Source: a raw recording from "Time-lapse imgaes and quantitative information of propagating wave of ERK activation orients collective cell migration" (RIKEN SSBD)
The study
The authors film living MDCK (dog kidney epithelial) cells to ask how activity of the kinase ERK relates to collective migration. Other recordings cover circular micropatterns, an ADAM10 inhibitor versus DMSO, and light-driven ERK activation.

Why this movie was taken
It is the co-imaging of ERK activity and myosin light chain (MLC). Cells express EKAREV-NLS, a nuclear FRET biosensor of ERK activity, and MLC-mCherry; 60x oil objective. Two panels show the same 108 x 45 µm region at the same time. Top: FRET/CFP ratio in pseudocolour, blue low, green intermediate, red high (inferred convention, numeric range unknown); brightness follows biosensor intensity and fine colour speckle is noise. Bottom: MLC-mCherry in grey, fixed contrast. 61 frames, 3 min apart (archive-listed interval), 0 to 180 min; 0.164 µm per displayed pixel, enlarged 3x. No drug or stimulus is recorded. The depositors rotated and cropped the images, so the original orientation and surroundings are unknown; the clip is probably an excerpt of a longer recording.

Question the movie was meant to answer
How do ERK activity and MLC distribution change over time in the same cells, and is there any relation between them and cell movement or shape?

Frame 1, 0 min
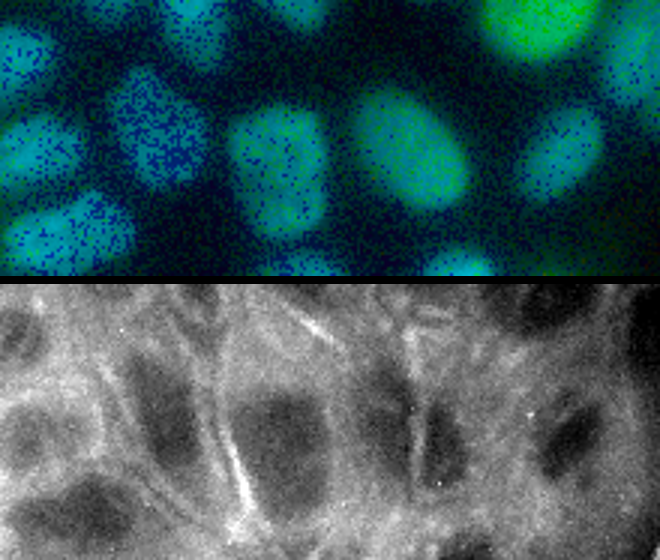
These MDCK cells form a cohesive epithelial sheet, in which each cell must coordinate its own contractility with its neighbours' pull. EKAREV-NLS sits in the nucleus and its FRET/CFP ratio rises when ERK phosphorylates it, so each nucleus reports its own cell's kinase activity. Myosin light chain is part of the non-muscle myosin II motor, which slides actin filaments to tension bundles and cell borders. MLC-mCherry shows where myosin is, not whether it is phosphorylated or pulling. In other work on MDCK sheets, ERK activity travels between cells in waves, linked to stretch and EGFR ligand shedding, and promotes contraction. The movie can test whether ERK changes precede, follow or ignore myosin and shape changes.

At the start ERK activity is low in most cells. One cell at the field's edge has a clearly higher ratio, and a central cell is slightly raised, so activity is uneven, though one frame cannot reveal a wave. Myosin is mostly diffuse in the cytoplasm and depleted from nuclei, with bright cables beside some cells, probably at borders or in basal stress fibres. One band crosses the central nucleus, perhaps a bundle above or below it. The MLC-poor area at one end contains a nucleus, so it probably holds a weak expresser rather than a gap.

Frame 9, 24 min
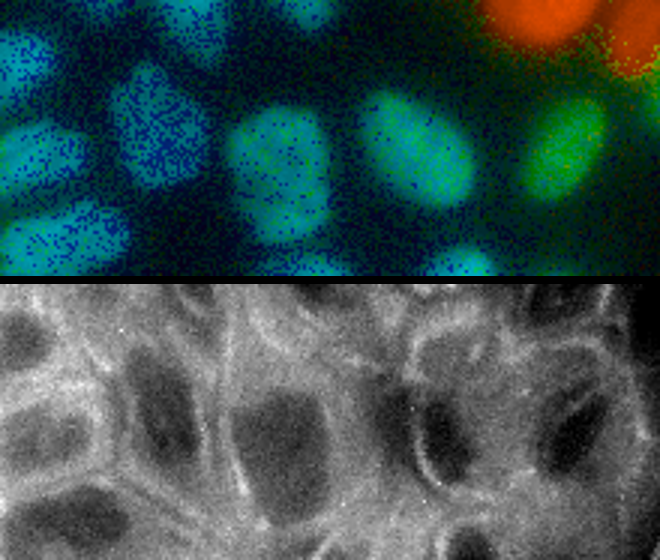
ERK activity is now switching on cell after cell, from the field's edge inward. The cell that started highest and its corner neighbour rise steeply between 9 and 15 min, then stay high, while the next cell in shifts only slightly until 21 min and is clearly raised at 24. Cells farther in remain low, so this could be the front of a wave, perhaps carried by shed EGFR ligands or by pull from activated neighbours, although three cells cannot settle that.

Myosin reorganises nearby. The band across the central nucleus bends into a hook by 9–12 min and joins an arc; by 15–24 min another rim outlines the newly activated cell's outer side. The band is therefore probably that cell's margin overlapping its neighbour, rather than an isolated bundle. This rearrangement begins before the cell's own clear ERK rise, so that rise did not start it; neighbour tension might. A cable among ERK-low cells fades meanwhile, so myosin also changes without a visible ERK change.

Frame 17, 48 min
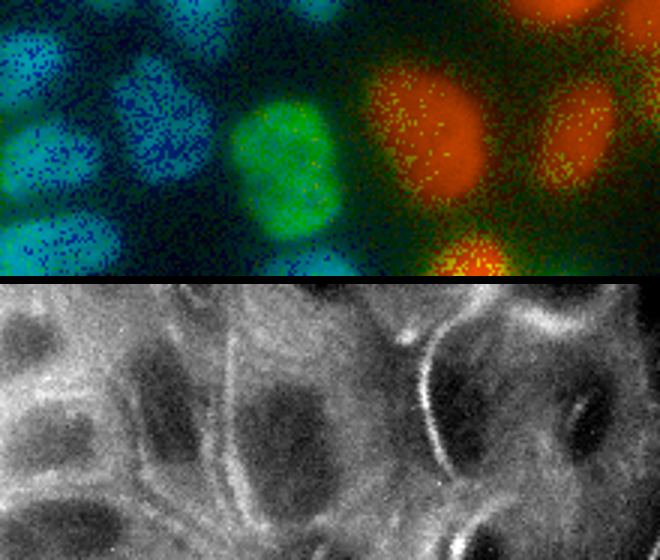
ERK activation is now relaying inward cell by cell, which makes a wave much more convincing than at 24 min. The slender cell nearest the first active pair is fully on by 27 min, the next jumps between 33 and 39, its lower neighbour between 39 and 45, and the two-lobed nucleus beyond begins at 48; deeper cells stay low. Each step takes roughly 12 min, about 2 µm/min, and earlier cells remain active. Each cell switches abruptly, which suggests triggered relay rather than passive diffusion.

Myosin gathers into cables along the wave's path. The hook and arc join by 36–39 min as the second cell switches on, then brighten strongly by 45 while surrounding cytoplasm dims, perhaps by recruitment. That timing weakens my assigning the band to the slender cell; its owner is uncertain. Joining starts near the ERK rise, but strengthening follows, consistent with ERK promoting contractility. Yet the two-lobed cell's far-side cable thickens before its ERK rises, perhaps from pull. Active nuclei shift a few micrometres toward the wave's source, more than deeper ones, as in other MDCK sheets.

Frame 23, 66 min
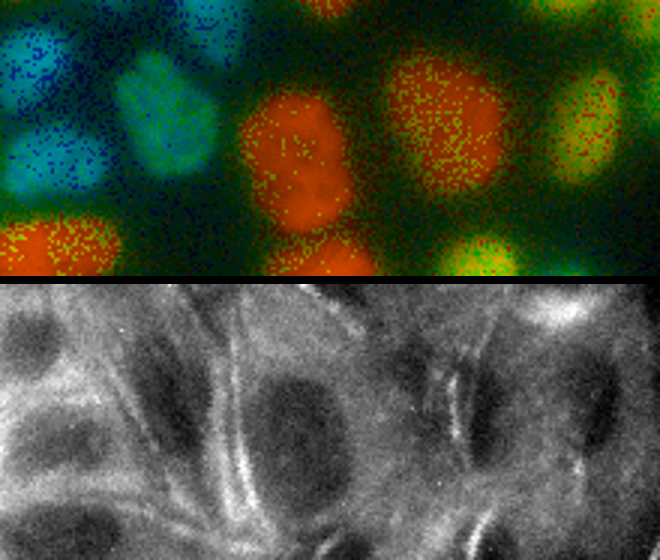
The ERK wave now has a back as well as a front, so each cell fires a pulse rather than staying switched on. The source cells, the slender cell and its lower neighbour all gradually lose activity from about 54–57 min, while their rises took only minutes. Ahead, the two-lobed cell is fully on by 51 min and the cell below it by 54. The front is uneven: the broad cell farther inward jumps from low to high between 60 and 63 min, yet a cell nearer the two-lobed one is only starting to rise at 66. The broad cell may have been triggered by neighbours outside the crop.

Myosin cables shift inward too. The bright arc fades and splits into thin strands from 54–60 min while the nucleus beside it still reports high ERK, so high ERK alone does not maintain that cable. Meanwhile the two-lobed cell's far-side cable becomes a stronger parallel pair after its activation, perhaps myosin on both sides of the border. ERK-active nuclei keep drifting toward the wave's source, as if pulled; the deepest barely move. The second nucleus also covers about 30% more area at 54–63 min than at 30, perhaps because the cell flattens or is stretched.

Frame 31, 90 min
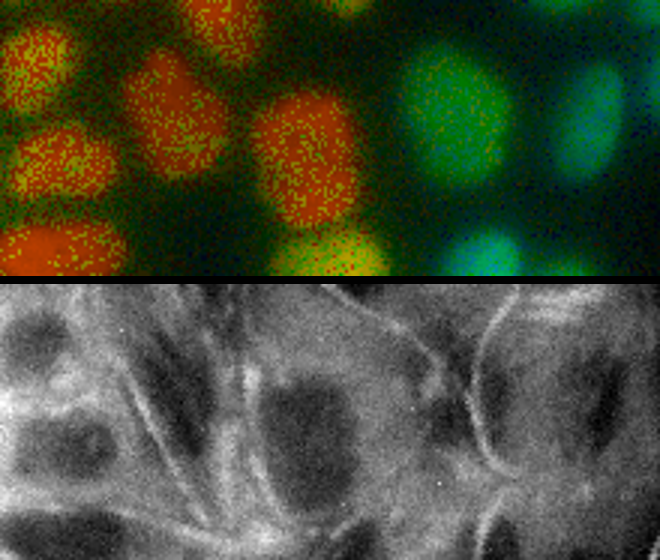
The ERK wave now reaches the deepest cells and leaves recovering cells behind. The cell just starting to rise at 66 min jumps by 69. Deeper cells follow at about 81 and 87–90 min, averaging roughly 1.4 µm/min across the field; waves of about 2.5 µm/min are reported in other MDCK sheets [PMC7935486]. The second cell, on since 39 min, declines gradually from about 72 and is at an intermediate level by 87–90. This slow fall after a fast rise supports a triggered pulse ended by slower negative feedback, probably dephosphorylation or receptor desensitisation.

Myosin cables shift inward again. The two-lobed cell's paired cable loosens into diffuse patches while its ERK stays high, repeating the earlier arc's behaviour. The next cable inward sharpens from 72–78 min, after its adjacent cell activates, so its assembly may follow activation. However, long, thin, curved cables also form beside the second cell as its ERK falls, perhaps as its borders come under tension, so cables do not require high ERK.

Newly active deep nuclei now drift 1–2 µm toward the wave's source, while the recovering slender cell barely moves, linking motion to the pulse.

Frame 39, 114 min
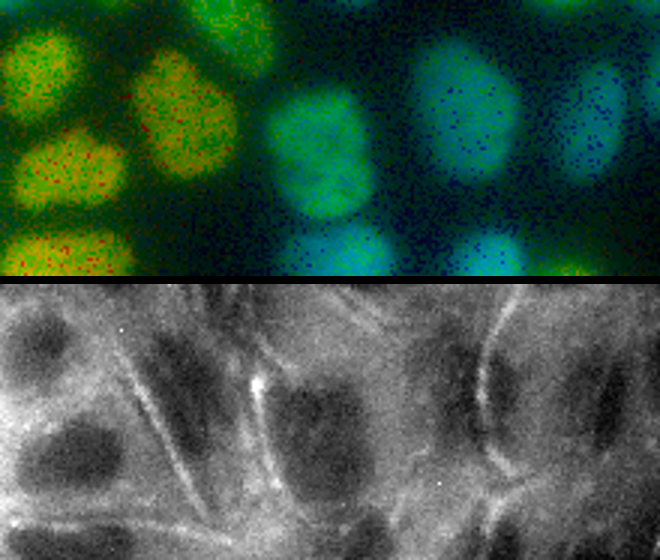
ERK pulses are now ending across the tissue. The two-lobed cell falls fastest: still high at 93 min, it is intermediate by 99 and approaches baseline by 111–114, about an hour after firing. The deepest cells, active only since about 81–90 min, already decline by 105–114. Their pulses look shorter, so recovery is probably not a fixed timer in each cell; fading input from neighbours could add to negative feedback.

Myosin cables outlast this fall. The two-lobed cell's inner border, patchy at 90 min, condenses again into a bright cable with a strong node as its ERK drops, while the diffuse strand beside it fades. The straight deeper cable strengthens until about 99–105 min, more than 30 min after its adjacent cell fired, then softens but persists. A thin strand beside the recovered second cell breaks down. Local tension or cable turnover may therefore matter alongside ERK.

The two-lobed and second nuclei still drift about 2 µm toward the wave's source, which weakens the tight link between motion and pulse: movement can outlast high ERK, perhaps through neighbours' pull.

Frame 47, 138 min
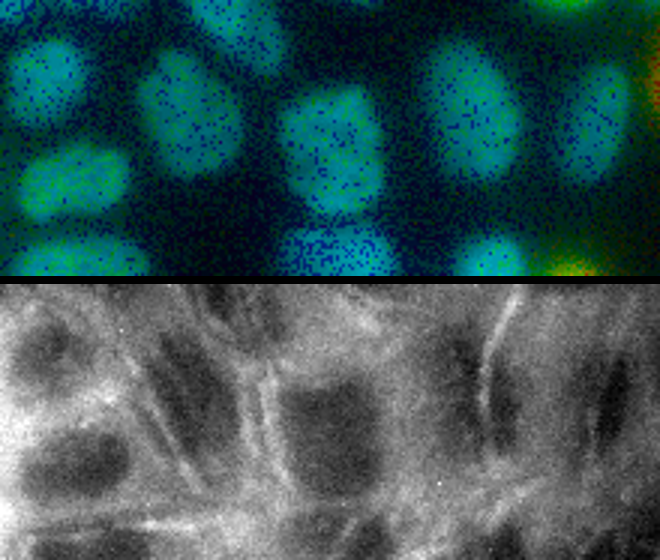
The first ERK pulse is now ending in the deeper cells, while activity stirs again on the side where the wave began. The deeper cells fall together from about 117 min to a low level by 135–138, although their onsets differed by about 25 min. This adds to the case against a fixed pulse timer; loss of a shared input, plus feedback, is plausible. Recovered cells show no matching drop, so a general ratio drift is unlikely to explain the fall. At the source side, a cell at the lower edge rises only partway by 126 min and then stalls, and another beyond the slender cell jumps to high by 132. The slender cell stays low, so neither rise is passed on and a second wave is not yet established.

Myosin cables mostly relax. The two-lobed cell's inner border resolves into a parallel pair by 123–126 and its node fades by 138; the straight deeper cable thins and the curved one over the second nucleus shortens. Nuclei still drift up to 2 µm sourceward, so residual tension or neighbours' pull probably outlasts ERK.

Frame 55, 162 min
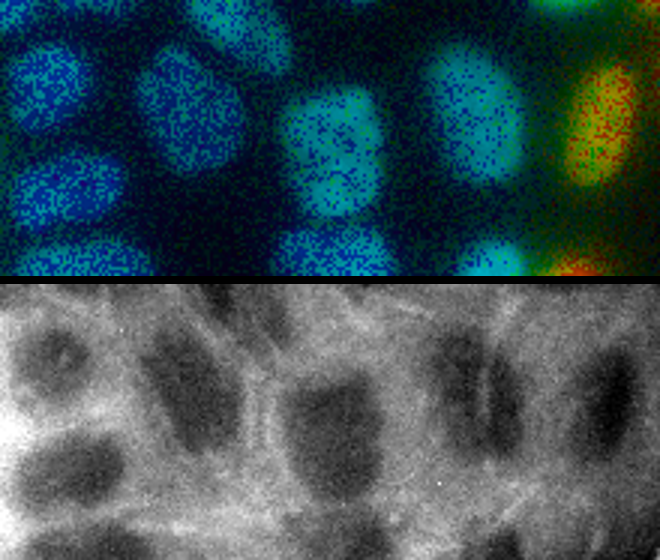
A second ERK wave now enters the field, with several source-side cells firing close together. The lower-edge cell, which had only risen partway, jumps to high between 150 and 153 min; the corner cell follows by 156–159; and the slender cell, low through 153, is intermediate by 159 and high by 162, roughly 135 min after its first pulse. Cells can therefore fire again. The earlier, isolated rise beyond the slender cell did not carry inward, so a relay may need enough active neighbours or a recovered receiver. The second cell remains low, so the relay inward is not yet confirmed.

The deepest cells keep losing ERK activity until about 159–162 and end below their starting level. Other recovered cells dip slightly too, so a small ratio drift may add to a true undershoot.

Myosin cables largely disassemble there: the straight deep cable disappears between 150 and 159. The two-lobed cell's inner cable briefly sharpens around 144–153 without an ERK rise, then softens; slight defocus may exaggerate this. Sourceward drift nearly stops, and one deep nucleus slips back about 1 µm, consistent with tension relaxing. The slender cell shows no new cable yet.

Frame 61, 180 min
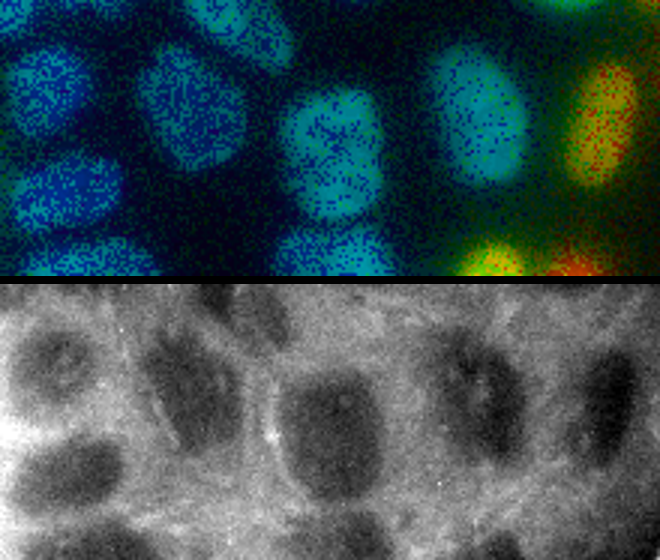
The second ERK wave now relays one cell further: the second cell's lower neighbour starts to rise around 171 min, climbs clearly by 177 and is moderately high and still rising at 180. It trails the slender cell by about 17 min, close to the 15 min of the first wave, which supports renewed relay, although the active lower-edge cell beside it could equally have triggered it. Both cells refire about 135 min after their first rise, perhaps reflecting the source's rhythm or recovery time. The slender cell's second pulse peaks lower than its first and eases slightly by 180, so recovery may be incomplete or the input weaker. The second cell, which fired before this neighbour last time, is still low, so the route is not fixed; it may be refractory or receive less ligand or pull.

Myosin again changes without matching ERK. The short strand over the second nucleus collapses to a spot by about 171–174 and fades. The two-lobed cell's inner border rebuilds a curved cable from 174, with a bright node at 180, and a thin strand appears beside the next ERK-low nucleus inward. Local tension may drive these. Nuclei barely move, so this second activation has not yet produced visible sourceward drift.

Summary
These MDCK cells relay ERK activity from neighbour to neighbour as pulses. Beginning at one edge (9–24 min), activation first passes inward about every 12 min per cell, near 2 µm/min. It reaches the slender cell by 27, the second by 39, the two-lobed by 51 and the deepest by about 90, averaging about 1.4 µm/min across the field. Rises take minutes and falls are slower, as expected for triggering followed by negative feedback; pulses last about 30–60 min. The source side recovers first; the deeper cells decline from about 105 and are lowest after 159. Isolated source-side rises at 123–132 are not passed on, but from 150 several source-side cells fire together; the slender cell refires by 162 and its neighbour is rising at 180, while the second cell stays low.

Nuclei move toward the source, against the wave: about 13 µm for the second and 9 µm for the two-lobed, fastest during their pulses and stalling after about 140 min. Myosin gathers into transient cables at probable cell margins, then largely disperses. Ligand shedding and neighbour pull, known from other work [PMC9573968], are likely relays, but neither is visible here.

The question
Partly. ERK dynamics are clear: 0, 48, 90 and 138 min show the wave enter, cross and end, and 162–180 show the second entering. Its relation to movement is fairly clear: most nuclei drift sourceward at about 4–6 µm/h during their pulse against about 1–4 or less before and after, though the last cells to fire move less and some movement outlasts high ERK (90–138). Its relation to myosin is looser: the arc peaks at 45, about 10 min after the adjacent cell fires, and the two-lobed cell's cable at about 63, 14 min after firing, but the deep cable peaks nearly 40 min after. Cables also form before ERK rises, disperse during high ERK and persist at low ERK (90, 138). Shape effects are weak: only the second nucleus clearly enlarges. MLC-mCherry does not report phosphorylation or force, focus varies, borders are unlabelled and few cells are seen, so the movie shows correlation, not cause.

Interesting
1. The last deep cells to fire have shorter pulses (about 30–45 min) than most earlier ones (about 50–60), and deeper cells fall within about 12 min of each other although their onsets span 25. One early cell, the second's lower neighbour, is also brief. Duration may depend on shared input rather than a cell-intrinsic timer. Moderately sure; test with brief optogenetic ERK activation of single cells, with and without EGFR or ADAM inhibition.

2. The second cell fired early in the first wave but is still low at 180, while its lower neighbour refires. It may be refractory or poorly coupled to the source. Sure of the order, unsure of the cause, and the recording may simply end too soon; test with longer imaging and repeated local stimulation.

3. The second nucleus covers about 30% more area soon after its ERK rises (54–63) than before (30), and has largely narrowed again by about 110 as ERK falls. The cell might spread or flatten as its neighbours pull, or the nucleus may rotate or change focus. Low confidence in the cause, since other nuclei do not clearly do this; test with 3D imaging of a nuclear and a membrane marker, plus traction force measurement and MEK inhibition.

